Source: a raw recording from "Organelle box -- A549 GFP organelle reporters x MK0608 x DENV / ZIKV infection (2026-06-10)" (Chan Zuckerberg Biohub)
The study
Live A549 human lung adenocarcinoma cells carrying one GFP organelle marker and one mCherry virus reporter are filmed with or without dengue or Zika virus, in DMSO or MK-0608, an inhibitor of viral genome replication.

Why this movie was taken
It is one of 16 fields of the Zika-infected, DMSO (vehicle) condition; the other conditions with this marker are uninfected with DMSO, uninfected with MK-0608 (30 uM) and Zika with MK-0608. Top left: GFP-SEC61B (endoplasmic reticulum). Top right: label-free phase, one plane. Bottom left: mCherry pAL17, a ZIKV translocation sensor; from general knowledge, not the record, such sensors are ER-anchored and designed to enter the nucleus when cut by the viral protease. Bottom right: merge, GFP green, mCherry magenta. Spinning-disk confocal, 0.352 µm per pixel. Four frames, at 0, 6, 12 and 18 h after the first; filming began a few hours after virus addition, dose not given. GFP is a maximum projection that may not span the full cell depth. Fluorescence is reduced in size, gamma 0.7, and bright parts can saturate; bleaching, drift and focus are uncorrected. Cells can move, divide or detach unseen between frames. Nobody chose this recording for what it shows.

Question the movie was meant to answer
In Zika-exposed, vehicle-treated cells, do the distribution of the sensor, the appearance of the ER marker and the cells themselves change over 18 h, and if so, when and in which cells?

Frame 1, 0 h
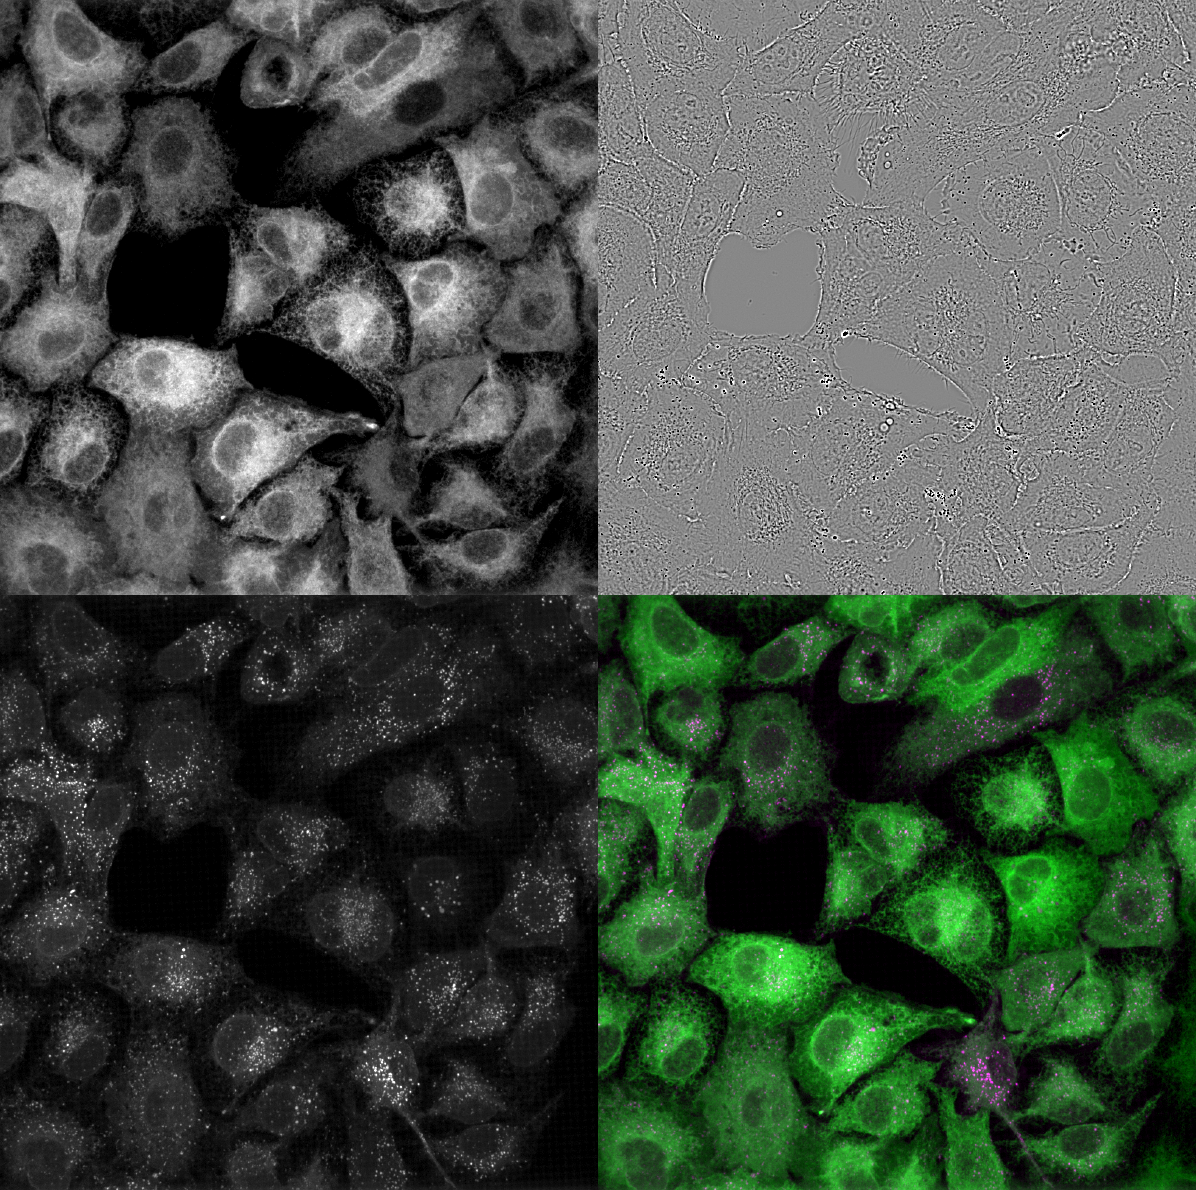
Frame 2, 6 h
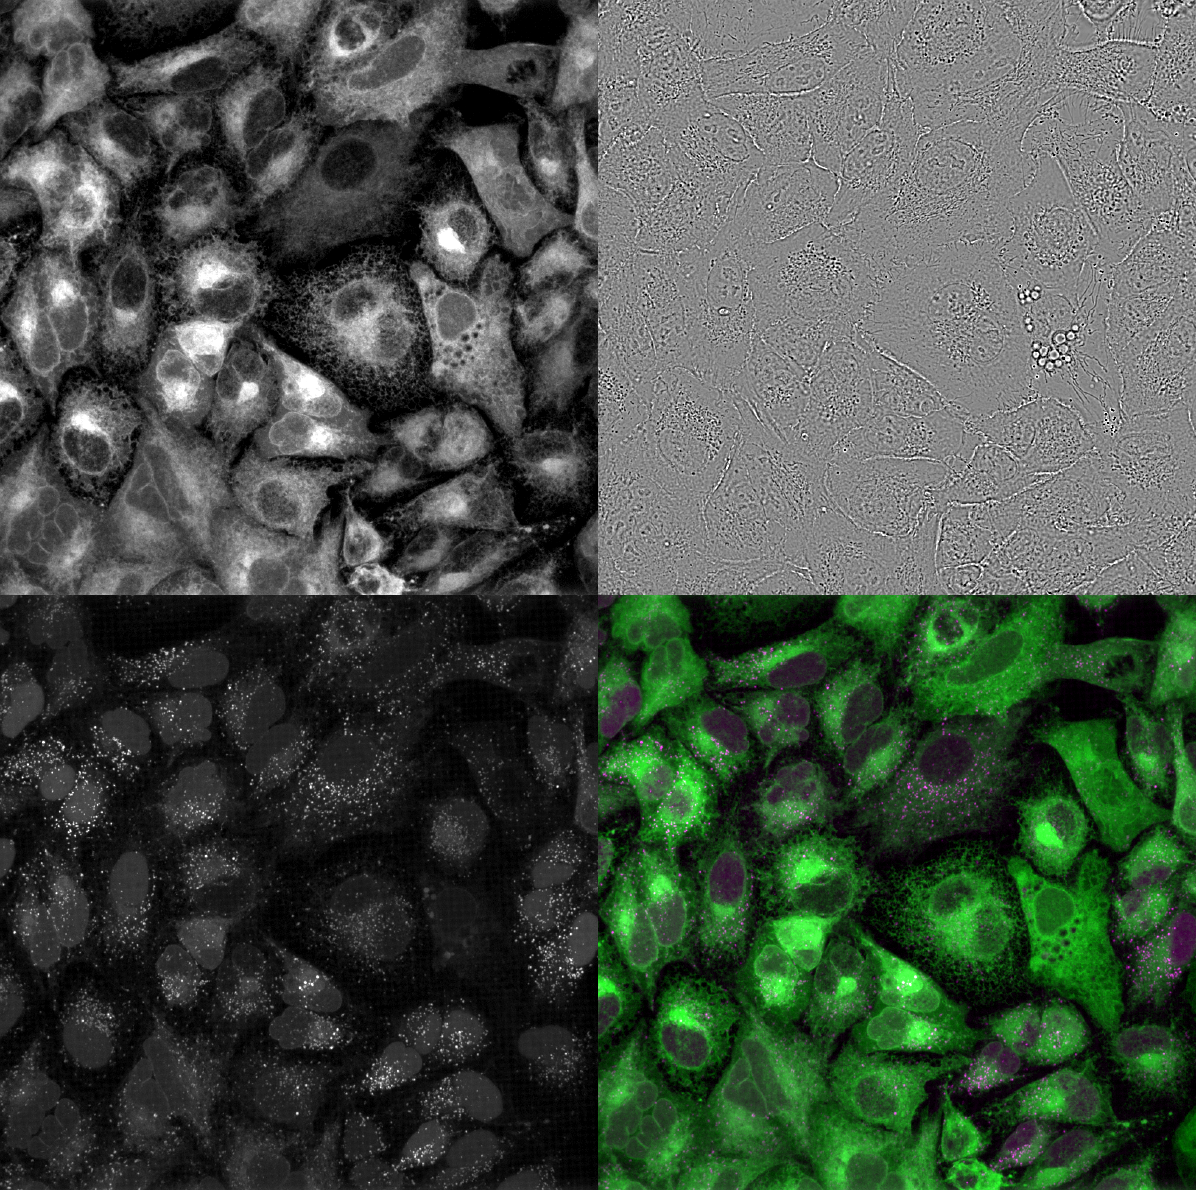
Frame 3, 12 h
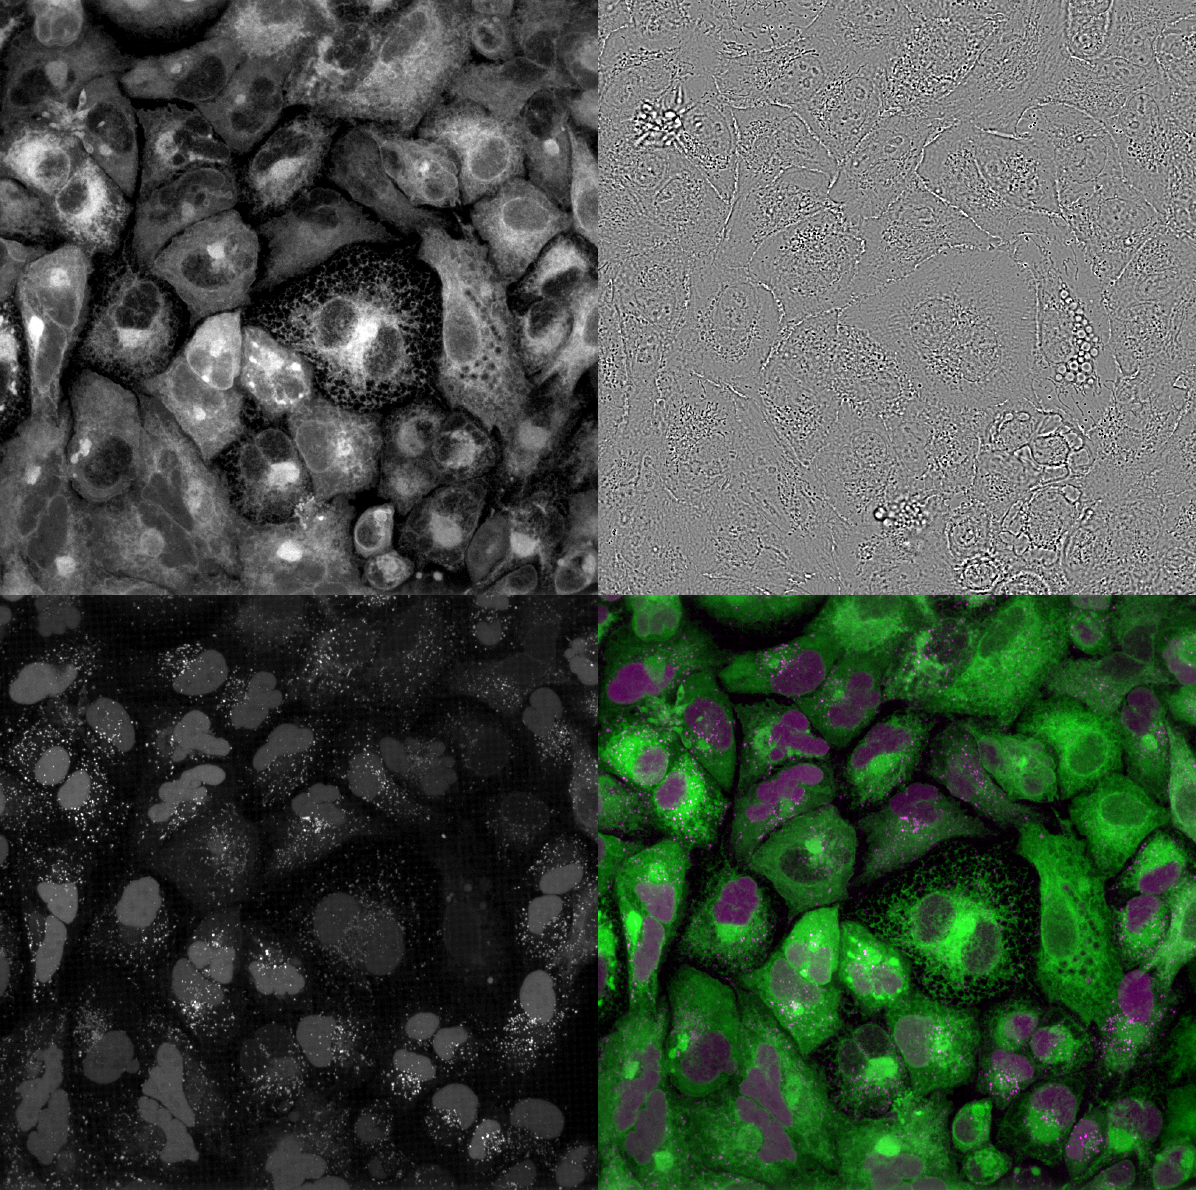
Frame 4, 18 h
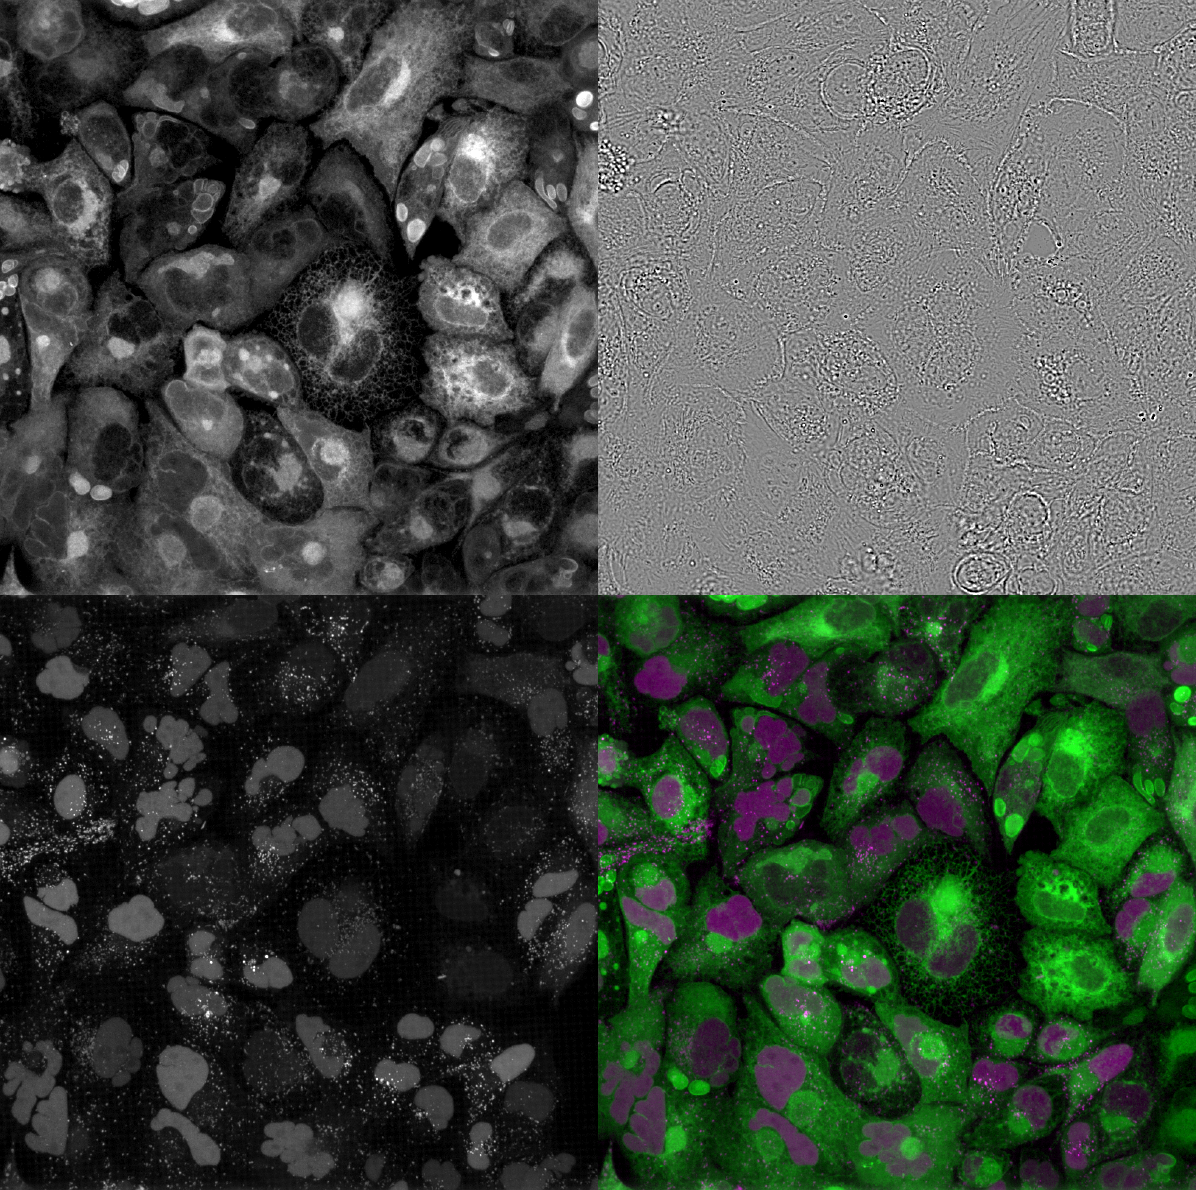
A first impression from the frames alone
Smooth oval SEC61B-rimmed bodies, hollow or filled, in several cells at 18 h. At 18 h several cells hold smooth ovals about 6-9 µm long, some with a sharp SEC61B rim and others filled, often near the cell edge. No comparable set is obvious at 0 or 6 h. Known flavivirus replication vesicles are far below this size, so these are not single vesicles. Inference: hollow and filled forms could be dilated cisternae and stacked or organized smooth ER, or stages of one structure. SEC61B overexpression could contribute, although the earlier notes report no such bodies in the uninfected fields examined.

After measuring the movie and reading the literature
Oval ER-marker bodies appear late in Zika-infected cells
In three of three Zika-exposed fields from one well, cells late in the movie hold smooth ovals several micrometres long that carry an endoplasmic reticulum marker and are nearly absent from uninfected or drug-treated fields; about a fifth of those checked hold the viral sensor as nuclei do, and the nature of the rest is undecided.

What the ovals are could not be tested: there is no z-stack, lumenal marker, viral stain or electron microscopy.

That they exist is clear. At 18 h the main field holds 17 smooth ovals that I picked by eye, in 7 cells including the three named; two sister fields gave 10 and 13. Most are 3-9 µm long. GFP-SEC61B exceeds the surrounding ring more than twofold in 29 of 40 and at least fourfold in 13 of 40. Some are nearly filled, others hollow.

They go with untreated Zika exposure and with late time. A detector requiring a sharp edge and a rim at least as bright as the core gives 7, 11 and 14 objects at 18 h in the three Zika+DMSO fields, against 1 in Zika+MK-0608 and 0 in each uninfected field. It is imperfect: it counts some blebs, misses touching ovals, and found 1 and 2 objects at 0 and 6 h in one Zika field; a looser setting gives 3 in the Zika+MK field. The Zika fields do not detectably overlap, but they share one well, and each control is a single field.

The set is mixed, which the first reader missed. Eight of 40 carry the sensor at more than half the nearby nuclear level, including the largest hollow body of the named cluster and three of four in the named slender cell; these may be nuclear lobes or micronuclei, though the slender cell is dimly labelled throughout. Thirty of 40 show no sensor enrichment, including the lower-left pair. Grape-like clusters in sister fields look like blebs.

For the sensor-poor majority, stacked ER is the best guess (about 40%), ahead of dilated vacuoles (about 25%). ER-stress whorls in print are oval, marked by GFP-Sec61β and preceded by a condensed Sec61β region, but reach only about 5 µm. Zika gathers ER into perinuclear compartments, and ER-derived vacuoles are reported for Zika. In two hand-chosen cells the perinuclear mass shrinks as ovals appear, yet the ovals hold more GFP than the 12 h mass, so simple transfer is not supported.

The maximum projection can make a shell look filled and can place a body from above or below within a cell; it would not by itself make ovals in one condition only. The first reader's observation stands; 'stages of one structure' is untested. New here is at most the late, live appearance of these ovals in Zika-exposed A549, not found in a search of open papers. Electron microscopy of sensor-poor ovals, and z-stacks every few minutes from 12 to 18 h, would decide.

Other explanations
(1) Dilated ER vacuoles of paraptosis-like death, 0.25. For: described for Zika (a review); hollow forms. Against: many cores are brighter than the cytoplasm, whereas an empty sphere should be dark as nuclei are; projection of a flat shell could still look filled.
(2) Nuclear lobes or micronuclei, about 0.15 as the main answer. For: 8 of 40 carry nuclear-level sensor, including the main hollow body of the cluster and probably 3 in the slender cell, i.e. bodies in 2 of the 3 named cells. Against: 30 of 40 lack it.
(3) Blebs, cell remnants, engulfed debris, about 0.15. For: grape-like clusters in the sister fields and many ovals at cell edges. Against: smooth outlines in attached cells and low phase contrast; depth untested.
(4) SEC61B overexpression alone, <0.05: no rimmed ovals in uninfected wells. Overexpression together with infection is open.
(5) Display, saturation or projection alone, <0.03: condition-specific and mostly unsaturated; projection could alter how filled or how internal a body looks.

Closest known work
Nearest, opened in passages: PMC8026990, ER-stress whorls, oval, up to 5 µm, GFP-Sec61β positive, from a condensed precursor; there thapsigargin and other stress in NRK and other cells, here Zika and A549, often larger, layering unproven. PMC10754076 (opened in passages): Zika ER clusters converge to perinuclear compartments of 50-300 µm2; accounts for the perinuclear masses here; no smooth peripheral ovals in the passages read. PMC7708840 (opened in passages): Sec61β-GFP with Zika in U87, dense perinuclear tubular matrix; no ovals in passages read. PMC4466586 (opened in passages): late ER whorls in neurons infected by tick-borne encephalitis virus, by EM. PMC6971992 (opened in passages): review, cites Monel 2017 (not opened) for ER-derived vacuoles in Zika infection. PMC11938384 (opened in passages): ER-derived vesicles in A549 killed by alpha1-oleate. PMC9640912 (opened in passages): live ER reporter for dengue; the search words returned no such bodies. PMC13288479, PMC13517270 (not opened): Zika aggresomes in A549; NS3-driven compartment. Left as new: only the live, late appearance of smooth SEC61B ovals in Zika-exposed A549, structure unknown.

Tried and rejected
Corrected from my first draft: 'GFP 4-6 times the cytoplasm' holds for 13 of 40 only; 'most lack sensor' is 30 of 40; 'eight more cells' is now 7 counted cells in all; fields 'may overlap' was tested and no overlap found. First detector gave no output. The edge-only detector counts perinuclear masses. The rim/core detector misses touching ovals, picks up bleb clusters and textured patches, and gives 1 and 2 hits at 0 and 6 h in C4_8, so it is an index. Whole-field ER texture did not separate conditions cleanly. mCherry across GFP bins shows no steep rise, so bleed-through is unlikely to explain sensor-filled bodies; equally bright lower-left ovals lack it. Only one field of each control was opened (limit of five).

